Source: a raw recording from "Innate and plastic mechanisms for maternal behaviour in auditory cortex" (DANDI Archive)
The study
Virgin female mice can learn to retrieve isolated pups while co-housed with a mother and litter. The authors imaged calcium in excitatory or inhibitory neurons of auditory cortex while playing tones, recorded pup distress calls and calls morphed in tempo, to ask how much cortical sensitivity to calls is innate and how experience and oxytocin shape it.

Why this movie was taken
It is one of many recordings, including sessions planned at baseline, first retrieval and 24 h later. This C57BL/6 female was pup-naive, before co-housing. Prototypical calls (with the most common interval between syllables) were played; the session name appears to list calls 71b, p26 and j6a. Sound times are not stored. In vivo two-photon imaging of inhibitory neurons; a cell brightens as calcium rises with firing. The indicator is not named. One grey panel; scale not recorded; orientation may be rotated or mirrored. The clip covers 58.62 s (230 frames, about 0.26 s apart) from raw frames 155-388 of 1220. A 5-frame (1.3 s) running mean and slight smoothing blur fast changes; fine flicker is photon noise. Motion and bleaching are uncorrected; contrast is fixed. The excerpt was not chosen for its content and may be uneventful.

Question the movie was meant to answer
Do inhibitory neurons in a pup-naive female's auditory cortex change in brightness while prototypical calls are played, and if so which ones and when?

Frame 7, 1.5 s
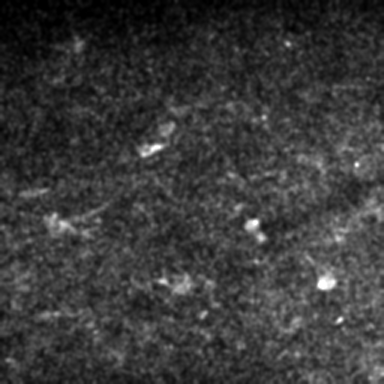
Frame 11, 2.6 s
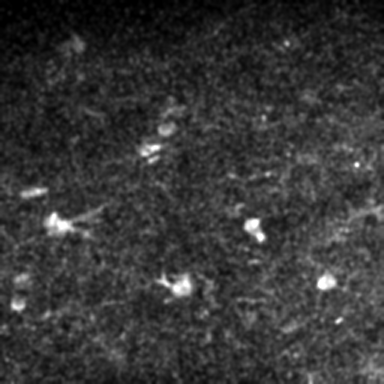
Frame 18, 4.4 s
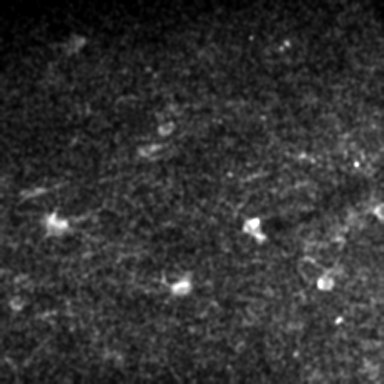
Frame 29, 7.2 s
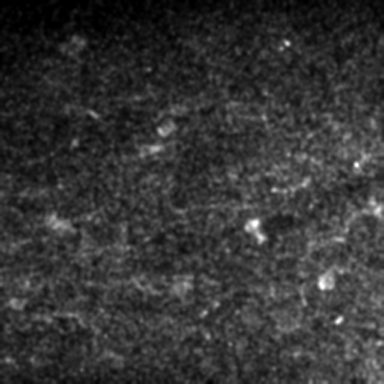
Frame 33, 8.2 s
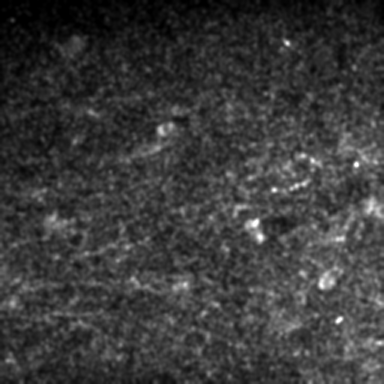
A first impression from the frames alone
The same few interneurons are recruited together repeatedly, in a changing order. Frames: the branched cell and lower central soma rise together from about 1.3 s, at 12.5-14.1 s, weakly at 29.4-29.9 s, and from 36.1 s. The elongated body leads the first event but joins late (39.9 s) in the last. The adjacent upper soma hardly changes. Inference: a fixed subset shares an input (sound, arousal or a local network), while each cell's timing varies. One returning focal plane should restore the same set in the same order. Events are irregular, about 7-17 s apart, so a strict stimulus cycle is not obvious.

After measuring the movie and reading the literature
Two inhibitory cells repeatedly brighten together
In one minute of recording from a pup-naive mouse's auditory cortex, two inhibitory cells brightened in the same four episodes (one faint, and one with their peaks 3 seconds apart) while a third joined only two, which looks like real cell activity of a known kind whose cause, including any link to the sounds, is untested.

The test that would decide the cause cannot be run: sound times, pupil and running are absent, and only 230 of 1220 frames are available. What follows is about the signal.

The pairing of two cells survives. The branched cell and lower soma both rise in four of four events, the third marginal. Their raw correlation is 0.87, and 0.79 after the first event; 227 background pairs at the same separation never exceed 0.38, and surround subtraction is not responsible. Peaks coincide within 1 s in three of four events at a low threshold and two of four at higher ones, still more than circular shifts give. Dendrites brighten too. The soma beside the elongated body stays uncoupled (0.11).

The wider claim is narrowed. The elongated body rises credibly in two of four events, and after the first its correlation with the lower soma is not significant. The first event also recruits a left bar, a far-left soma and the right ring cell, which respond weakly or not at all later. Across this field, mean correlation after removing shift, global light and trend is not above chance, so this is a pair with occasional partners, not a fixed ensemble.

Order does differ between the two large events. The elongated body leads by about 0.5 s in the first. In the last the lower soma follows the other two and peaks 3 s after the branched cell; branched-before-elongated is not secure because their intervals touch. The last event is a chain of steps, one shared by all three cells near 39 s. No general rule about order follows.

Could processing produce it? The 1.3 s running mean smooths traces and raises correlations between slow signals; circular shifts and background pairs carry the same smoothing and do not reproduce the pair. It blurs onsets equally in all cells, so the 3 s offset survives, while sub-second lags deserve caution. A single focal plane allows focal change: the first event and late last event have unusual tissue texture (5th and 3rd percentile), so amplitude there may be partly focal. The excerpt limits the count to four events.

Correlation above chance occurs in four of five other movies and not in NV41. In another field of this mouse the pattern repeats across two recordings (0.57 after regression, p=0.001). The three cells themselves could not be re-found.

I infer shared network or arousal-linked drive plus private input; call-evoked firing remains open. Coupled and uncoupled interneurons are known in visual cortex (PMC6557841) and mixed arousal relations in auditory cortex (PMC10216262). The source paper could not be opened. Only the seconds-long shift in timing is left as possibly new, on two events.

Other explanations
1. Call-evoked responses (about 25%): calls were played and cells with like tuning would co-rise. Peaks at 2.6, 14.1, 29.6 and 40-43 s are irregular and the global signal has one weak autocorrelation peak (24.8 s, 0.22). Neither excludes it, since response failure or several call types would also look irregular.
2. Motion or focal change as the main cause (about 7%): for it, spot3 dips in E1 (385 vs 465), masked-plane similarity is low in E1 and late E4 (5th and 3rd percentile), and nuisance signals explain 19-38% of the three cells' traces. Against it, E2, E3, early and middle E4 are ordinary (29th, 86th, 92nd, 48th), similarity correlates -0.15 with the branched cell, and the 21 s excursion raises neither cell. It may add to E1 amplitude.
3. Chance overlap (about 3% for the pair; about 40% for the elongated body's membership).
4. Direct coupling between the cells (about 5%): seconds-long E4 offset is against; time resolution prevents a test.

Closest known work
Nearest: PMC6557841 (opened). Awake mouse V1: spontaneous within-type correlations average 0.56 for PV, 0.28 for VIP; SST cells divide into uncoupled (0.02) and coupled (0.31), and locomotion changes coupling by type. Same: coupled interneurons beside an uncoupled one. Differs: V1, subtypes known; no onset order in the passages read. What is left: seconds-long changes of relative timing, seen here in two events.
PMC10216262 (opened at passages): SOM and Non-SOM cells of auditory cortex relate heterogeneously to arousal without sound; pupil and running measured, unlike here.
PMC9683790 (abstract only): VIP cells in auditory cortex recruited by reinforcers.
PMC12685297 (abstract only): repeats of one sound activate differing ensembles; not interneuron-specific.

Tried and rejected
- Motion as sole cause: registration, row-comb and speed indices (at most 0.35 with any of the three cells), spots, plane similarity, regression.
- Residual correlation as proof: after nuisance regression the pair keeps 0.85, but residuals of all pairs rise (branched-elongated after 9 s 0.25 to 0.52), probably because shared regressors add common variance. I therefore rely on raw traces and background pairs, not on these residuals.
- Surround subtraction as a source: same r=0.87 without it.
- Saturation (0.02% of pixels) and repeated frames (frame differences never below 4.9): no.
- Stimulus cycle: no conclusion.
- Elongated body's half-times in E2 and E3: rises of 1.0 and 0.7 noise units, not interpretable.

